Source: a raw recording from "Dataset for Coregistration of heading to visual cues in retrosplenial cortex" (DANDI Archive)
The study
The authors ask how retrosplenial cortex aligns the sense of heading with visual landmarks. Awake mice are head-fixed under a two-photon microscope in an air-floated circular chamber with wall cues. A motor turns the chamber and the mouse walks with the floor, so its heading relative to the cues changed while its head stayed still.

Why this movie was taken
It is one of many recordings, from a session in which wall cues were swapped between recordings; which cue arrangement was present and whether lights were on are not stated. Female mouse SKKS089 (TITL-GCaMP6s, Slc17a7-Cre) expresses GCaMP6s, brighter when a neuron fires, in excitatory cell bodies and neuropil. One fluorescence panel, 2.18 µm per pixel (about 830 µm across). 180 frames cover 0 to 53.7 s, about 0.3 s apart (10 raw frames/s assumed; a file field says about 20). Chamber still until 3.8 s, then turning at about 21 degrees/s from 3.9 s to the end; back at the starting heading at 21.6 and 39.0 s. Each frame averages 3 raw frames, binned 2x2 and lightly smoothed, with fixed contrast; no motion or bleaching correction. The clip is an excerpt, and the picture may be rotated or mirrored.

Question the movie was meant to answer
Does activity of individual neurons or neuropil relate to chamber rotation or heading, and if so, where and when?

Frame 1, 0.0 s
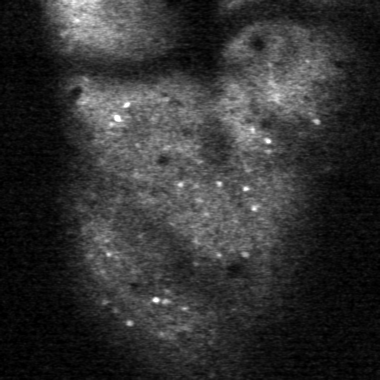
This field is retrosplenial cortex in an awake mouse, where excitatory neurons lie in a dense felt of their own dendrites and axons, the neuropil. When a neuron fires, calcium enters and GCaMP6s brightens within a few hundred milliseconds, then fades over a second or more, so brief bursts leave a lingering trace. In other work, some retrosplenial neurons fire over a narrow range of headings, combining visual landmarks with self-motion and vestibular signals. Turning the chamber will sweep the mouse through its headings relative to the wall cues; a heading-tuned cell should brighten once per turn at the same angle, whereas a cell driven by motion or arousal need not.

For now the chamber is still and the heading is fixed. Roughly twenty compact spots about the size of cell bodies stand out from diffuse, grainy neuropil, including a close pair in the upper left and another near the lower end. They may be firing, or may simply hold high resting fluorescence; one frame cannot tell. Most other neurons blend into the neuropil, as expected for sparse activity. The broad unlabelled bands are probably surface vessels blocking light, and the small round gaps probably vessels diving into cortex.

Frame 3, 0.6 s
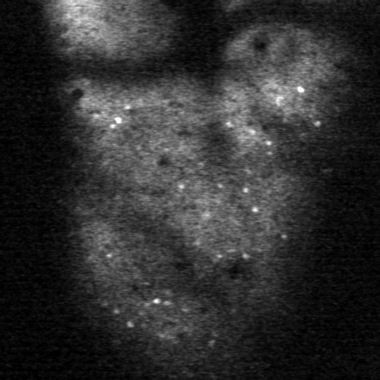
Individual excitatory neurons are starting and ending calcium transients while the chamber, and so the heading, stays fixed. In the right-hand patch of cortex below the round vessel gap, one cell body goes from blending into the neuropil at 0.3 s to among the brightest cells at 0.6 s. That fast onset fits a burst of spikes letting calcium in. A fainter cell also appears beside the dark band left of that patch.

Meanwhile the upper cell of the upper-left pair fades step by step, as does one mid-field cell, probably as calcium is cleared after earlier firing; these two were therefore probably active at the start, rather than just high in resting fluorescence. The lower cell of the pair stays bright.

The whole field slips about 4 µm, vessels included and mostly within the first 0.3 s, as if the brain were settling after a movement. A slight focus change could contribute to weaker changes, but not easily to one cell lighting up alone. With heading constant, these transients may reflect ongoing activity, body movement or arousal; none yet shows tuning.

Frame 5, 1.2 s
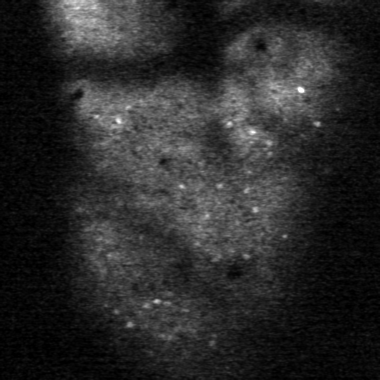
Retrosplenial neurons and their neuropil are losing calcium together after shared activity that was probably already ending when the clip began. Neuropil dims by about a tenth between 0.6 and 1.2 s, and cells in mid-field, beside the dark band and in the lowest patch fade over several frames, most losing half their extra brightness by 1.2–1.5 s. That gradual course fits calcium clearance as GCaMP6s reports it. The bright upper-left cell, which had held its level, now dims too. Its small lower neighbour drops mostly within 0.3 s, which is fast for clearance, so a slight focus change may add to that one. The brain has almost stopped sliding sideways, so lateral movement explains little.

Against this decline, the right-hand cell that lit up at 0.6 s is still among the brightest at 1.2 s. This fits GCaMP6s outlasting a burst, or continued spiking; the two cannot be separated here. Below and to the left of it, another cell beside the dark band brightens by 0.9 s and stays up, a modest rise that probably reflects new firing. With heading still fixed, none of this shows tuning.

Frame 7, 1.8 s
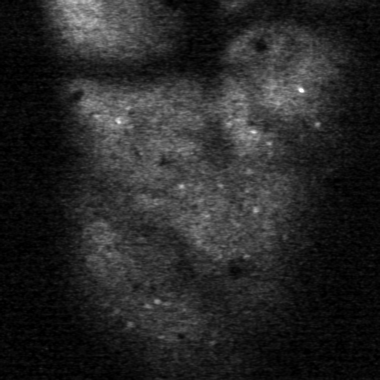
The shared decline in calcium continues and is nearly complete. Neuropil dims by a further 8% between 1.2 and 1.8 s, bringing the total fall since 0 s to about a fifth, and widely separated cells fade with it, including two above the large lower vessel gap and several in the lowest patch. Most of these fades began before 1.2 s and run smoothly over one to two seconds, so clearance after common earlier activity is the simplest reading. The mouse may have moved just before the clip, recruiting these cells, but its body is not visible.

A depth shift is not excluded. A small round gap darkens in the lowest patch at 1.8 s, but the mid-field vessel gap shows no lasting change and the brain moves only about 0.5 µm sideways. In other work, running often shifts the imaging plane by up to 5 µm, a change that matters less for cell bodies than for synapses [PMC7318612].

The cell that lit up at 0.6 s stays bright, so its calcium is probably still raised and it does not share the common decay. Heading remains fixed, so no tuning can be read yet.

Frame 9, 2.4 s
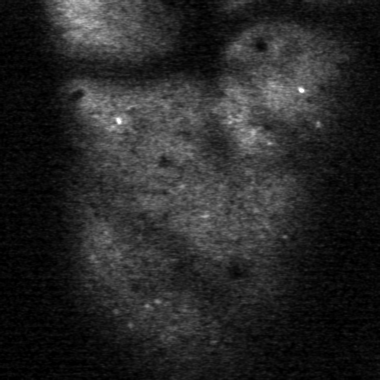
One upper-left neuron brightens against a quiet background, growing stepwise from moderate at 1.8 s to among the brightest cells by 2.4 s. This is probably the cell that dimmed around 1.2 s. Renewed spiking and calcium entry best explain the rise, because neuropil has stopped falling and stays level and the brain moves less than 0.5 µm sideways. Coming back into focus remains possible but has no clear support.

Elsewhere the last of the earlier activity drains away. Two mid-field cells sink toward the neuropil, the right-hand one nearly halving its contrast between 2.1 and 2.4 s after a slower fade, a step quick enough that focus or noise may add to clearance. The bright cell beside the dark band left of the right-hand patch loses about a quarter of its contrast by 2.1 s. The gap that darkened in the lowest patch at 1.8 s is gone by 2.1 s, so it lasted a single frame and says little about lasting depth change.

The right-hand cell that lit up at 0.6 s stays bright, so sustained firing is possible, or an indicator near its ceiling. Heading is still fixed.

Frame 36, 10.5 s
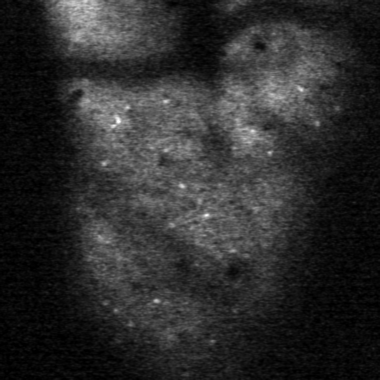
The turn, which began at 3.9 s and has carried the mouse roughly 130 degrees by 10.5 s, recruits a group of excitatory neurons, and the brain begins to lurch. From about 6.9 to 7.5 s the upper-edge cell, the cell beside the upper-left one, one lower in mid-field and several in the lower-left tissue brighten in turn. This begins before the cortex jumps about 8 µm near 8.1 s, so spiking is a better cause than displacement. Neuropil peaks with the jump.

The group then fades stepwise over 1–2 s and neuropil dims until 9.9 s, as expected when calcium is cleared. The right-hand cell, bright since 0.6 s, stays so through the jump and declines only from about 9.3 s, again more like falling calcium than lost focus. A second jump of about 5 µm at 10.2 s is followed by brightening of neuropil and two other mid-field cells. The upper-left cell seems curved at 10.5 s because its small lower neighbour reappears beside it.

The mouse probably shifted posture at each jump; its body is not visible. Motion, arousal and heading remain confounded within one turn; the 8.1 s heading returns near 25.6 s, when tuned cells should brighten again.

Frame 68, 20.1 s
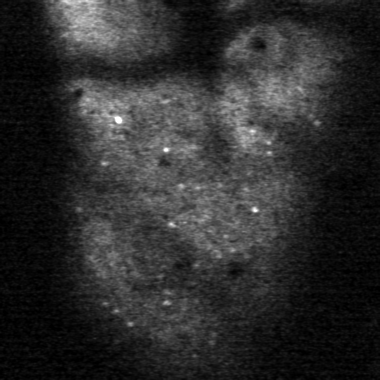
Brain movement and retrosplenial activity now recur together about every 2–3 s. The cortex lurches 4–6 µm at 13.2, 15.3, 17.7 and 19.8 s, slides back slowly between lurches, and after each one neuropil brightens at once and dims over the next second or so. The mouse probably corrects its posture in steps as the floor carries it, and the signal may reflect movement-related firing, depth change or both.

Within this cycle, particular cells come and go. The upper-edge cell, the one above the mid-field gap and that cell's neighbour are bright at 17.7 s, about 280 degrees into the turn. The first two belong to the group seen near 8.1 s, roughly 200 degrees earlier, and the upper-edge cell also flared at 15.3 s, so a single narrow heading preference fits poorly. The gap cell's brief dip at 19.8 s coincides with a lurch, so movement probably explains it. The right mid-field cell recovers after each lurch.

The upper-left cell sinks almost into the neuropil at 11.4–12.0 s, returns within 0.3 s at 12.3 s and stays bright to 20.1 s, about 330 degrees. It is therefore not steadily bright, though its fast return could be renewed spiking or refocusing. The right-hand cell has faded.

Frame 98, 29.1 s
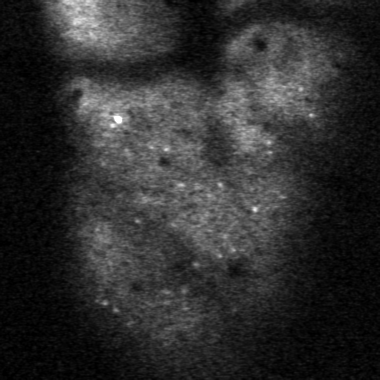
The cycle of lurches and shared brightening carries on into the second turn, now about 155 degrees along. The cortex jumps at 22.2, 24.6, 27.0 and 28.8 s, by 3–6 µm, and neuropil brightens each time. At 27.0 s scattered cells rise with it, including one in mid-field and two beside the upper-left cell. The right-hand patch cell nearly triples in contrast within 0.3 s, far more than the neuropil, then fades over about 1.5 s, so it probably fired. By 29.1 s the gap cell, the upper-left cell's small neighbour and the right mid-field cell stand out again within 0.3 s, just after another jump, so movement or focus may help.

The heading test fails for the group. Near 25.6 s, where the 8.1 s heading recurs, the cell beside the upper-left one and the lower mid-field cell stay faint. The upper-edge and gap cells brighten slightly earlier, with the 24.6 s lurch, but the upper-edge cell had already flared near 21.6 and 22.5 s. The right-hand cell, bright over the first 120 degrees of turn one, was dim until about 110 degrees of this one.

The upper-left cell stays bright throughout, arguing against narrow heading tuning.

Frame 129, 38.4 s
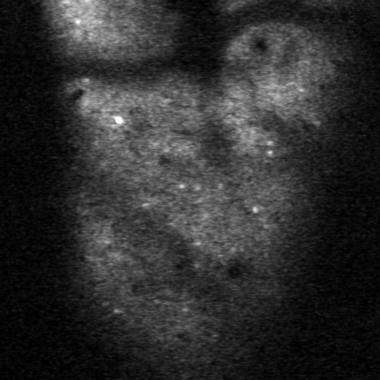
Neuropil and scattered neurons dim together and then recover as the mouse nears the end of its second turn, about 300 to 350 degrees. Neuropil peaks at 36.0 s after a small lurch, sinks stepwise to about 37.5 s and rises again by 38.4 s with a lurch of about 5 µm at 38.1 s. Earlier lurches at about 31.5 and 33.3 s each brought the same rise and fall. The dip is therefore one trough of a cycle that repeats every 2–3 s. A similar trough near 19.5 s in the first turn, about 10 degrees earlier in heading, is expected by chance and does not indicate heading-locked activity.

Within the cycle, cells differ. At 37.8 s a left mid-field cell, one in the uppermost patch and two at the edge of the right-hand tissue appear within 0.3 s, just before the largest displacement, and three mid-field cells follow in a row by 38.4 s. New spiking is possible, but the left cell becomes a streak, so tissue movement contributes.

The upper-left cell stays bright even through the dip. It is often near the top of the displayed range, so modest changes in its firing could be hidden; its small neighbour and the gap cell are faint.

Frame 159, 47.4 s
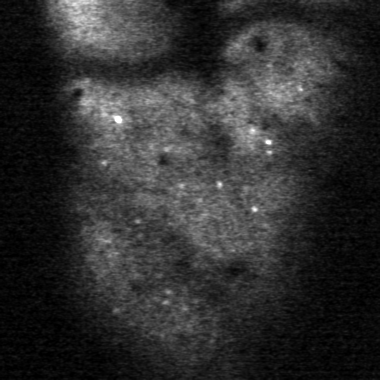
Neurons and neuropil brighten together with a lurch about 160 to 175 degrees into the third turn, after a quieter stretch. Neuropil and the right mid-field cell stay low from 45.3 to 46.5 s. The cortex then jumps about 7 µm near 47.1 s, as it did by 6–9 µm near 41.4 and 44.1 s, and neuropil rises by a fifth. Cells stand out beside and below the upper-left cell and in the right-hand tissue. The spot beside the upper-left cell fades within 0.3 s, too fast for GCaMP6s clearance, so movement contributes. The right mid-field cell keeps rising to 47.4 s and the rightmost of the three cells in a row more than doubles in one step, better fitting new spiking.

A cluster brightened at 29.1 s too, about 10 degrees earlier in heading, but its members differ: the upper-left cell's lower neighbour, bright then, stays dark now. With a lurch every few seconds, such near-matches are expected and do not support angle-locked firing.

The right-hand patch cell flared at 40.2 s, before the next lurch, and again at 44.4 s, roughly 25 to 115 degrees into this turn. It had been dim at those headings in the second turn, so its activity is not reliably tied to heading. The upper-left cell remains bright.

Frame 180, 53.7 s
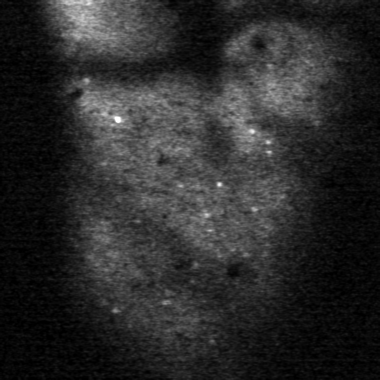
Scattered excitatory neurons and neuropil share another brief rise and decline with a lurch about 260–275 degrees into the third turn. The cortex jumps about 8 µm near 51.6 s, following one of about 5 µm at 49.5 s. At 51.9–52.2 s the right mid-field cell, the cell above and to its right, the upper-left cell's small neighbour and a row above the lower vessel gap stand out. All fade over roughly a second, the small neighbour included, with neuropil lowest near 53.1 s, as expected for GCaMP6s clearance. The cell above and to the right was already rising before the jump, so it probably fired rather than merely moving into view. By 53.7 s another jump begins, and neuropil, the right mid-field cell and the rightmost cell in the row rebound together.

The trough near 53.1 s is one more phase of the 2–3 s cycle, and troughs fall at many headings in each turn, so no preferred heading is implied. Posture correction, gait, arousal and brain movement remain the likely causes; the mouse's body is not visible. The upper-left cell stays bright to the end, still showing no narrow tuning. Heading tuning remains unproven for any cell.

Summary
Retrosplenial excitatory neurons sit among neuropil, and spiking should brighten GCaMP6s quickly and let it fade over a second or more. Before rotation (0–3.8 s), cells and neuropil dimmed together over about 1.5 s, probably as calcium from earlier activity was cleared, while one right-hand cell lit up alone at 0.6 s, probably from a spike burst.

During turning, a group of cells brightened from about 6.9 s. From 8.1 s to the end the cortex lurched 2–9 µm about every 2.4 s (range 1.5–3.3 s), then slid slowly back. Within about 0.3 s of each lurch neuropil brightened, by about 14% on average, and then decayed over about a second; some cells, such as the right mid-field one, doubled in contrast while others barely changed. Posture corrections on the turning floor probably drive the cycle. Movement-related firing may ride on it, but depth shifts, common during running in other work [PMC7318612], may contribute too. The upper-left cell is bright almost throughout, except for a deep fade at 11–12 s.

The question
The movie answers partly for movement during rotation and not for heading. The cortex moves little from 0.9 s to 3.8 s, and regular lurches with shared brightening begin about 4 s into the turn. Constant turning does not itself impose the rhythm: in another recording of this mouse at the same speed, large lurches were nearly absent for about 36 s.

About seven pulses per 17-second turn do not fit one preferred heading, and field brightness does not repeat at matching headings between turns. After in-plane motion correction, no more of about 120 spots repeated with heading than chance predicts, although strong narrow tuning added artificially was almost always detected. The right-hand cell is bright early in the first and third turns but not over the same headings in the second. The upper-left cell shows no narrow tuning, though its brightest changes are hidden at the top of the display range. With about 10% of retrosplenial neurons classed as head-direction cells in other mice [PMC8823706], weak or rare tuning could be missed in under three turns.

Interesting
1. Movement and fluorescence pulse together. The mouse may be carried round by the floor, then step to recover its posture, moving the brain or recruiting neurons at each step. I am confident of the rhythm and the movement, but unsure how much is firing. In another animal, smaller lurches (about 3 µm) came with little neuropil brightening, so movement need not brighten the field. Filming the paws and imaging a calcium-independent red marker in the same cells would separate them.

2. Activity and lurching start at different times. Several cells brighten from 6.9 s, about 3 s into the turn and a second before the first lurch. The mouse may tolerate being carried, become aroused, then start stepping. Confidence is low, from one onset; repeated start–stop trials would test it.

3. The upper-left cell stays bright through most dips, yet nearly disappears at 11–12 s and returns within 0.3 s. It could fire tonically with a pause, leave the imaging plane briefly or overexpress GCaMP6s. Checking for indicator in the nucleus, a reference depth stack and recording its spikes would distinguish these.

